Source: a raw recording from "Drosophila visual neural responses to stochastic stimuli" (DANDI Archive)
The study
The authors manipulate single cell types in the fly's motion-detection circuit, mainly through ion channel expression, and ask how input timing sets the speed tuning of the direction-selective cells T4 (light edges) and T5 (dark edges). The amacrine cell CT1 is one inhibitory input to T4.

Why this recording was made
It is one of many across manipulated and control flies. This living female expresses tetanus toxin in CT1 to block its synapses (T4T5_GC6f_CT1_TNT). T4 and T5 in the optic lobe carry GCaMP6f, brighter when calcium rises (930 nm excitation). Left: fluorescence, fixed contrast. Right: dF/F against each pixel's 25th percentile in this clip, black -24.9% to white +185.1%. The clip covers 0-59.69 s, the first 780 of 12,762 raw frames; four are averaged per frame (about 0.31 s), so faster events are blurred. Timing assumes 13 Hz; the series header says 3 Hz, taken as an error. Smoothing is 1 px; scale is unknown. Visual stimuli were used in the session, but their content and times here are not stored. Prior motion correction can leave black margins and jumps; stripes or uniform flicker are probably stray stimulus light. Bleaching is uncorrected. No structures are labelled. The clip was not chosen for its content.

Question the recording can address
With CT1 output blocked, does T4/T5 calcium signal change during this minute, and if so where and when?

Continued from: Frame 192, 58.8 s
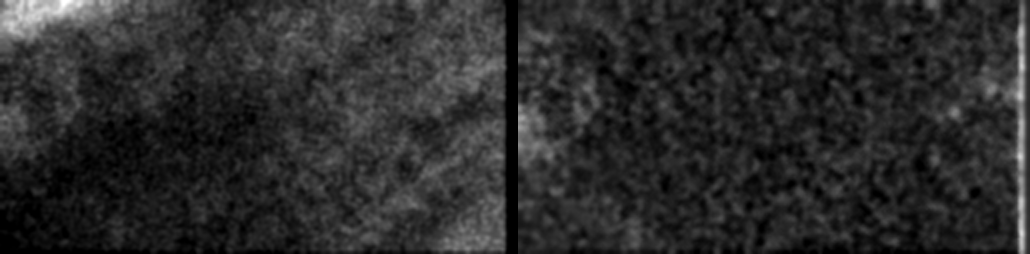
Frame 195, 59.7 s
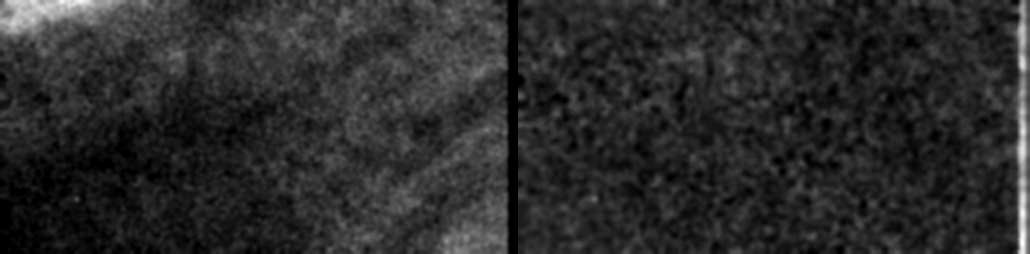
The T4/T5 population ends the minute near its low calcium level, about 4% above it across the field, as the last local signal, at the tissue's edge near the opening ring, disappears. It weakens by 59.1 s and is lost by 59.4 s, a decay that GCaMP6f clearance could produce. But at 59.1 s a thin dark line appears beside the bright corner strip, as at 5.2 s, and a faint curved process shows at the foot of the dim central tissue. Both are gone at 59.4 s, so a depth or tilt change probably contributes.

Over the minute, the field is raised in long episodes at 0-2, 8.6-15, 35-47 and from 57.2 s, and most strong local GCaMP6f rises fall within or close to them. The 8.6-15 s episode begins by adding nearly equal light to dim and bright tissue, so much of it is probably stray stimulus light rather than calcium. The brief bursts inside the episodes are the better candidates for visually driven activity, with the V-shaped neurite at 1.5-1.8 s and the cluster at 32.0 s least explained by movement. Without stimulus times and matched controls, this neither shows nor rules out an effect of losing CT1 inhibition.

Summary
T4 and T5 neurons compute the direction of moving light and dark edges by comparing differently timed inputs from neighbouring points in visual space. In other work, CT1 gives GABAergic input to the null side of both T4 and T5 dendrites (PMC7069908, PMC7655108); here tetanus toxin should silence it, leaving T4 with Mi4 and C3 but T5 with no other GABAergic input mapped to that side. GCaMP6f signal across the tissue is raised by about 30-43% at 0-1.5 s, 22-40% at 8.6-14.5 s, 7-18% for most of 35-47 s and up to 13% from 57.2 s, and is low between. Brief local rises ride on this: a ring (0.0 and 6.5-6.8 s), a V-shaped neurite (1.5-1.8 s), an edge patch (9.8-12.6 s), bands and cores moving across the tissue (38.5-44.6 s), a beaded branch (45.8-46.2 s) and a bundle-side set (41.5, 48.9, 57.5 s). Some coincide with tissue shifts, but many do not.

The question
The movie answers this partly. T4/T5 fluorescence does change, both across the field for seconds and locally for about 0.3-3 s. The step at 8.6 s adds nearly the same light to dim and bright tissue, so stray stimulus light probably supplies much of it; the rise at 35-47 s scales with tissue brightness, so calcium may contribute there. All five other flies examined, controls included, show broadly similar bright periods near 10-24 and 34-47 s. In this fly, locally active area is about four times larger in those periods than at 26-32 and 50-56 s, although the tissue moves about as much in both, so visually driven calcium is likely for part of it. The V-shaped neurite and the 32.0 s cluster are least explained by movement; those at 5.2, 25.8 and 36.0 s are mostly movement. Two genetic controls show short bursts near 12, 24, 35 and 47 s with quiet between, whereas this fly's bursts are more scattered, but different imaging planes and unknown stimulus times prevent blaming CT1 block.

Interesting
First, the field brightens and dims with a repeat of about 24 s that the other flies share. This probably marks a repeating light stimulus, which could restore the missing timing; I am fairly confident of the shared repeat, less of its cause. Stimulus records or an unlabelled region would test it.

Second, cores and a short process beside the axon-like bundle brighten together at 41.5, 48.9 and 57.5 s, often with the hooked neurite. They may share retinotopic input, or a depth the brain revisits. Confidence in calcium is moderate; a calcium-insensitive marker and fast volumes would separate these.

Third, the swelling on the beaded branch brightens at the same place at 39.4 and 45.8-46.2 s. Varicosities may admit calcium most strongly, but simply being thicker could make them brighter. Confidence is low to moderate; sparse T4 or T5 labelling with faster volumetric imaging, under known stimuli and with controls, would help.

